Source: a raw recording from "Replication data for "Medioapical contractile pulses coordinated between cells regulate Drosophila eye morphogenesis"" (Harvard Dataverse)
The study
The authors film the apical surface of the retina in intact, living Drosophila pupae, through the opened pupal case, while the lattice of cells between ommatidia is remodelling. The collection covers wild-type eyes with F-actin and myosin II reporters, laser ablation in single lattice cells, and eyes overexpressing Rho1.

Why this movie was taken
It is one of several wild-type recordings of F-actin, with no listed stimulus. Grey is Utr-GFP, which reports F-actin. Per the caption, each ommatidium has four cone cells and two primary pigment cells, framed by secondary (edge) and tertiary (corner) lattice cells and bristles; nothing is labelled in the frames. Single panel, 63x confocal, 0.085 µm per pixel (field about 46 by 49 µm), 120 frames about 6.2 s apart, about 12.3 min. Pupal age is not in the file; the paper's measurements are at 28 h after puparium formation. There is one plane per time point, probably a projection of a thin apical stack, so depth is lost. Drift, focus or bleaching can alter position and brightness. Light smoothing and a fixed contrast were applied; brightness cannot be compared with other movies.

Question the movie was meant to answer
How is F-actin distributed across the apical faces and junctions of retinal cells, and does this, or cell shape, change over minutes?

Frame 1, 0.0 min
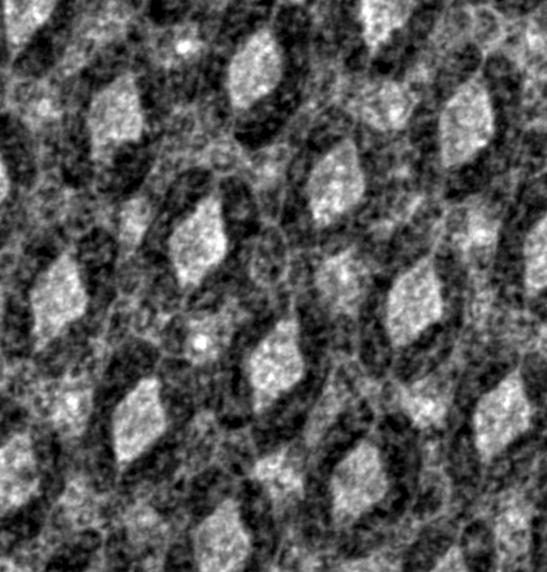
The fly retina here is a single epithelium tiled by repeating ommatidia. At this pupal stage its cells already have their identities, and the lattice between the units is being refined as cells lengthen, shorten or exchange contacts. These shape changes depend on F-actin in two apical pools: belts along adherens junctions, and a web across the medial apical face. Myosin II can tension both, and in other epithelia medial webs often assemble and contract in pulses. With no stimulus given, this recording asks whether the F-actin pools and cell outlines fluctuate over minutes.

The cell types already differ strongly in apical F-actin. Each cone-cell quartet forms a densely Utr-GFP-labelled diamond, too uniform for its four cells to be told apart. The two primary pigment cells wrap it as an F-actin-poor collar; the thin line leaving some diamond tips is probably the junction where the two primaries meet. Between the collars, lattice cells carry intermediate, uneven F-actin: some faces hold a medial meshwork, others are sparse inside thin junctional outlines. The compact, very bright foci within broader patches are probably bristle cells, though concentrated medial actin in lattice cells could look similar. One frame cannot show whether this unevenness reflects stable cell differences or different phases of a pulse.

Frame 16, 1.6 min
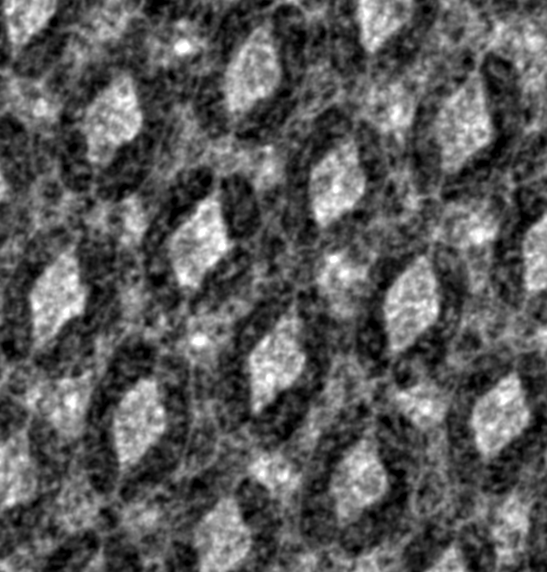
The lattice cells' apical F-actin rearranges within tens of seconds, while the tissue's architecture holds. Between neighbouring ommatidia, one lattice cell began with a thin, ring-like F-actin outline around a fairly sparse face. By about 0.6 min the ring had broken into bright nodes on the cell's flanks, and by 1.6 min much of the face had lost about a third of its F-actin while the lower margin had gained some. The cell's side borders stayed in place about 3 µm apart, so filaments probably moved or turned over between medial and junctional pools without the junctions being lost. Near the upper right corner, sparse, outlined faces instead gave way to a slightly denser patch. Sites changing in opposite directions argue against a simple focus shift, but one such change is not yet a contractile pulse.

The cone-cell quartets keep their outlines, yet their F-actin looks more mottled, suggesting an internally mobile web. Most of the compact foci persist in place, favouring stable structures, probably bristles, over transient medial pulses. No lattice cell clearly exchanges neighbours.

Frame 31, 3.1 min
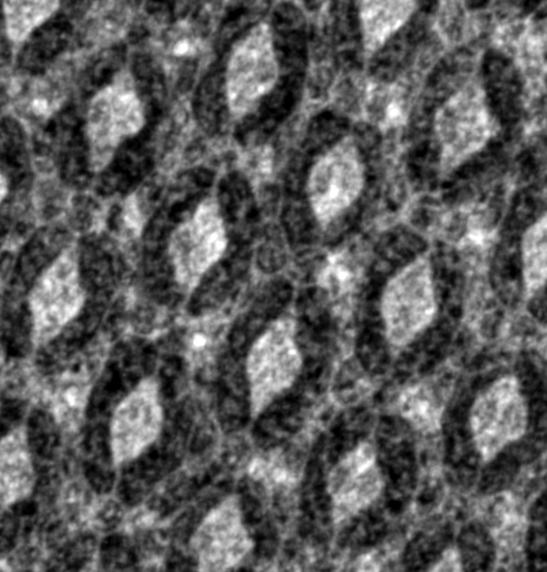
A lattice cell between the central ommatidia refills its apical face with F-actin. The face that had become sparse by 1.6 min now holds a fine medial web, about 1.6 times denser by 3.1 min, inside a rounded outline that stays about 3 µm wide. This reverses the earlier loss, as medial filament assembly or return from the junctions would. Beside it, small F-actin-poor holes bounded by filaments open, so neighbouring faces are not filling together. The change resembles the filling half of a medial pulse, but the face did not measurably narrow, so contraction is not shown.

The adherens-junction network is intact: primary pigment cells show thin F-actin outlines, and lines at the poles of several cone-cell quartets mark where the two primaries meet. About as many outlines sharpened as faded since 1.6 min, so their clarity varies from site to site instead of across the field.

One probable bristle group changes from two blurred foci to a star with radiating strands, while other compact foci stay fixed. Cone quartets keep their outlines as their internal mottling shifts, consistent with web turnover without shape change. No neighbour exchange is evident.

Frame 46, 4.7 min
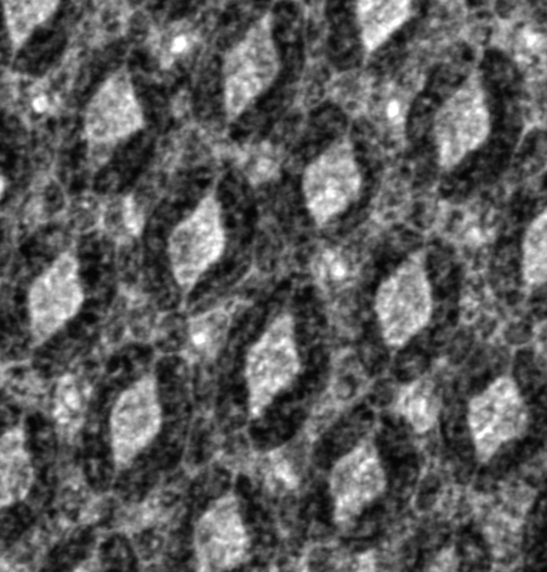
Lattice-cell F-actin keeps reorganising at different sites without an obvious change in tissue layout. Where several lattice cells meet between ommatidia, the crisp, branching junctional lines of 3.1 min give way by about 3.6 min to small loops and meshwork, and a loose web persists to 4.7 min. Over the same interval, a corner beside a neighbouring primary pigment cell gains a brighter F-actin node and strand, distinct from about 3.9 min. Between the central ommatidia, the recently refilled lattice face keeps most of its medial web throughout. Such different fates at neighbouring sites are hard to explain by a focus shift, so they probably reflect filament turnover or redistribution between junctional and medial pools.

The star-like probable bristle group loses its radiating strands but keeps its focus, suggesting a stable core with a changeable surround. One cone quartet's notched margin fills out, but the quartets otherwise hold their shape. I see no coordinated contraction or neighbour exchange.

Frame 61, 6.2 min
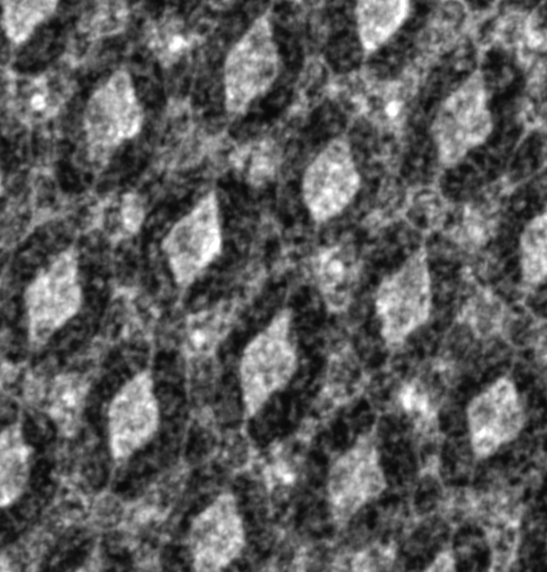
Lattice cells load and unload their apical faces with F-actin on separate schedules. Near the pole of one ommatidium on the right, a rounded F-actin ring with a textured, banded interior forms where there had been loose meshwork; its medial signal rises by about a third from 4.8 min to a peak near 5.8. Between the central ommatidia the opposite happens: a lattice face filled until about 5.1 min takes a triangular outline by 5.4, then loses about 40% of its medial F-actin by 6.2. That face has now emptied, filled and emptied again, a repeated medial cycle, though its width changed little and contraction remains unproven. Around a central probable bristle, the corner strand loosens, while a thin filament line sharpens below it after about 6.0 min, probably along a junction with a primary pigment cell.

Opposite changes at the same moment favour local filament turnover or exchange between medial and junctional pools over focus.

Most bristle-like foci persist, but one patch beside the rightmost ommatidium resolves into two separate bright foci by about 5.7–6.2 min. One central cone quartet becomes slightly more angular, probably a small margin adjustment, but ommatidial packing is unchanged.

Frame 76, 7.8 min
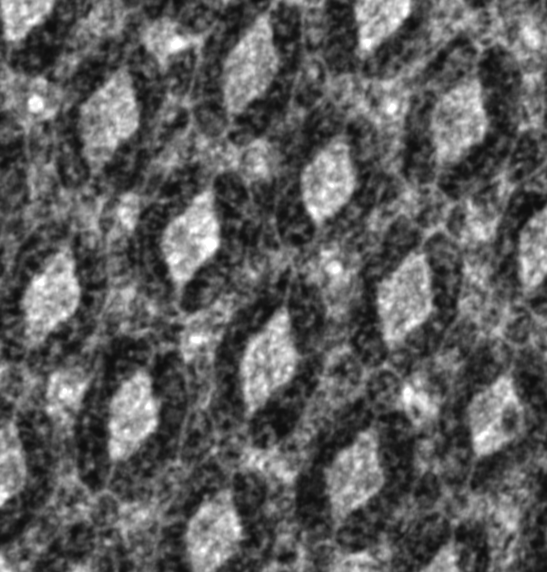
One cone-cell quartet, the rightmost complete one, opens a local gap in its apical F-actin web. A rounded, F-actin-poor spot about 1 µm across dims from about 6.5 min near the quartet's outer margin and falls to about half the surrounding signal by 7.3 and a third by 8, while the quartet keeps its outline. Local web disassembly or displacement by a vesicle or membrane dimple could produce this. A simple focus shift is less likely, because neighbouring quartets remain filled.

Lattice-cell F-actin continues its unsynchronised remodelling. The textured ring near an ommatidial pole on the right loses about a third of its medial F-actin, and crisp branching junctional lines now run there. The central lattice face refills by about 7.4 min, while a face between the lower central ommatidia empties over the same period. Between two ommatidia on the left, an edge lattice cell gains thin, roughly parallel junctional outlines from about 7.2 min.

One probable bristle focus below the central ommatidia spreads into a patch, so it may instead have been medial lattice-cell actin. No neighbour exchange is evident.

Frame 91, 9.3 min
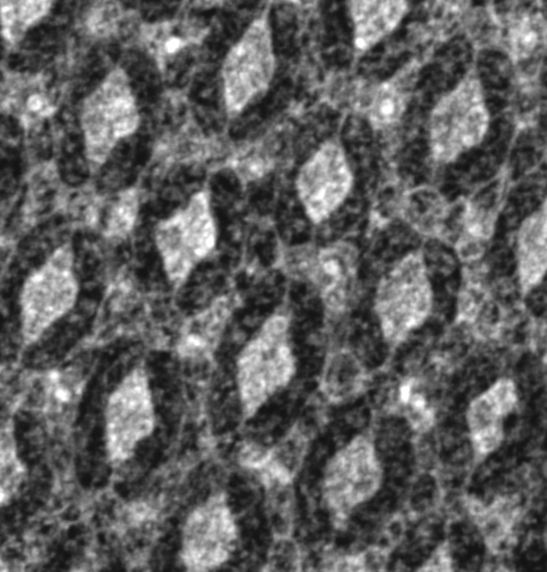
The rightmost cone-cell quartet's F-actin gap reaches its edge. The gap deepens to about a quarter of the quartet's signal while its thin outer rim bows outward by roughly 1 µm and fades, leaving by 9.3 min a notch continuous with the primary pigment cell's F-actin-poor face. The outward movement would fit an expanding dimple or vesicle under a thinning web better than a primary cell pushing inward, but F-actin alone cannot show which membrane moved. The central-left quartet also becomes concave on one flank from about 9.1 min, so quartet margins are locally deformable.

Lattice cells keep remodelling independently. The central lattice face empties again, losing nearly half its medial F-actin by 9.1 min. On the right, a rounded outline re-forms by about 9 min around the face that earlier held a textured ring, now with a sparser interior. Around a central bristle-like focus a denser, triangular meshwork gathers by about 9.1. Local filament assembly or redistribution probably drives these opposed changes.

Ring-like haloes around some foci would fit a shaft encircled by its socket cell, strengthening their bristle identity. Ommatidial packing is unchanged.

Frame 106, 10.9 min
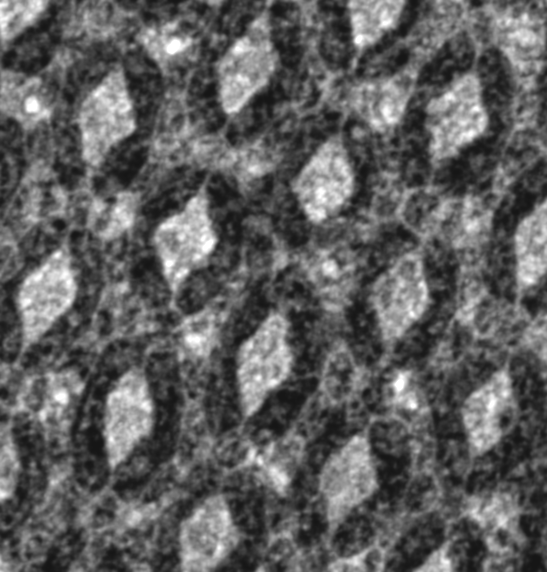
The rightmost cone-cell quartet rebuilds the rim around its F-actin gap but not the web inside it. The open notch persists to about 10.1 min, then a faint outer rim returns by 10.4–10.9, enclosing a spot that still carries only about a third of the surrounding quartet's F-actin. Actin regrowing along the cell margin could restore the rim, as could retreat of an overlapping primary pigment cell. Margin loss was therefore transient, while the web gap has now lasted more than three minutes. The concave flank of the central-left quartet also straightens.

Between the lower central ommatidia, a lattice cell's rounded outline stops standing out as its face refills with medial F-actin from about 10 min; by 10.9 the face is about 10–15% narrower and more pointed. Medial web gain with a narrowing face is what a contraction would produce, although one event in one plane does not establish a pulse. The central lattice face, by contrast, stays sparse.

Around the central bristle-like focus the triangular meshwork loosens after about 9.9 min, while patches around two upper foci grow broader and denser and their haloes become less distinct, so local redistribution and focus probably both contribute. Ommatidial packing remains unchanged.

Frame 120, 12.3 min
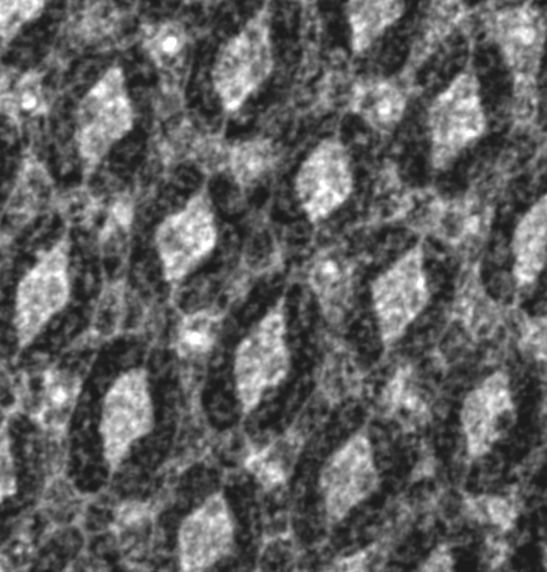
The lattice cells keep redistributing apical F-actin on their own schedules to the end. Between the left ommatidia, one lattice cell's borders become clear by about 11.6 min around a narrow, tapered face, whose interior does not gain F-actin; parallel junctional lines sharpen beside it. Elsewhere faces fill: between the lower central ommatidia medial meshwork thickens by about a quarter until the rounded outline dissolves into it, and the central lattice face refills weakly near 11.4 min, then thins again. That face has now filled three times about four minutes apart, suggestive of medial pulsing, but three rounds of unequal size do not show a regular cycle.

In the rightmost complete cone-cell quartet, the gap stays open at about a third of the surrounding signal behind a thin rim. A gap lasting over four minutes suggests a stable local clearing or an underlying vesicle or dimple, not rapid web turnover. Near that ommatidium, one of a pair of bright foci disperses between about 11.5 and 11.9 min, so not every compact focus is a permanent bristle structure. Haloes reappear around upper foci, supporting bristle identity, although focus may contribute.

Over 12 minutes, F-actin reorganises within minutes while cell neighbours and ommatidial packing hold. Myosin and membrane markers would be needed to test whether contraction drives these changes.

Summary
The pupal retina is one epithelium in which each cell type maintains a different apical F-actin arrangement. Cone-cell quartets carry a dense web, primary pigment cells remain F-actin-poor, and lattice cells combine thin junctional belts with a patchy medial meshwork.

Lattice-cell F-actin rearranged site by site over one to a few minutes. One central lattice face was sparse at 1.8, 6.2 and 9.1 min and filled with medial F-actin near 3.2, 7.4 and, more weakly, 11.4, while its borders stayed roughly 3 µm apart. A face on the right gathered a textured ring that peaked near 5.8 and was dispersing by 7.2. A lower central face emptied by 8.0 and refilled by 11.6. Lattice sites more than about 2–3 µm apart varied independently, often in opposite directions, and overall sharpness varied by only a few percent around a slow decline, so focus does not explain most of this. Filament turnover or exchange between medial and junctional pools probably does.

Cone quartets largely kept their shape. The rightmost complete one opened an F-actin gap by 7.3, notched by 9.3, regained a thin rim by about 10.4, and kept the gap to the end. Cell neighbours and ommatidial packing showed no clear change.

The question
The movie answers this partly. The distribution is clear from 0.0 min onward: dense apical webs in cone quartets, sparse faces with thin outlines in primary pigment cells, and variable medial and junctional F-actin in lattice cells. F-actin changes over minutes: compare the central lattice face at 1.8, 3.2, 6.2, 7.4 and 9.1 min. These repeated fillings, about four minutes apart, are suggestive of medial pulsing, but three rounds in one cell do not establish a regular cycle. Shape change is less certain: quartet margins deform locally (9.3 versus 12.3), and one lower central lattice face narrowed by about 10–15% between 9.3 and 10.9 as its medial F-actin rose, whereas the central face's width did not track its F-actin. Without depth, membrane or myosin markers, these frames do not establish contraction or junction-length change.

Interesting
1. A cone-cell quartet holds a gap in its web for about five minutes. Its rim bowed outward, was lost near 9.3 and returned by about 10.4, but the interior stayed at about a third of the quartet's F-actin or less. A similar marginal gap lasts for minutes in another wild-type eye of this set, so it is not unique. It could be local disassembly, a vesicle or dimple, or encroachment by a primary pigment cell. The F-actin change is fairly certain; its cause is not. Two-colour membrane and F-actin z-stacks would separate them.

2. Some stable bright foci gain and lose haloes (upper foci at 9.3 and 12.3), perhaps a bristle shaft within its socket cell, yet one focus beside the rightmost ommatidium resolved by about 6 min and dispersed by 11.9. I am moderately confident of bristle identity for the stable foci but unsure whether the haloes are dynamic or focal. Shaft- and socket-specific markers with z-stacks would test this.

3. Cone and primary pigment cells touch, yet their apical F-actin contrast persists throughout. This may reflect different actin regulation and mechanics: later in pupal life, myosin II is about twice as high at cone–primary contacts as between cone cells (PMC5443664). I am confident of the contrast in Utr-GFP, less so of total F-actin, since reporter expression may differ. Phalloidin staining, cell-type-specific perturbation of actin nucleators and laser ablation would test it.

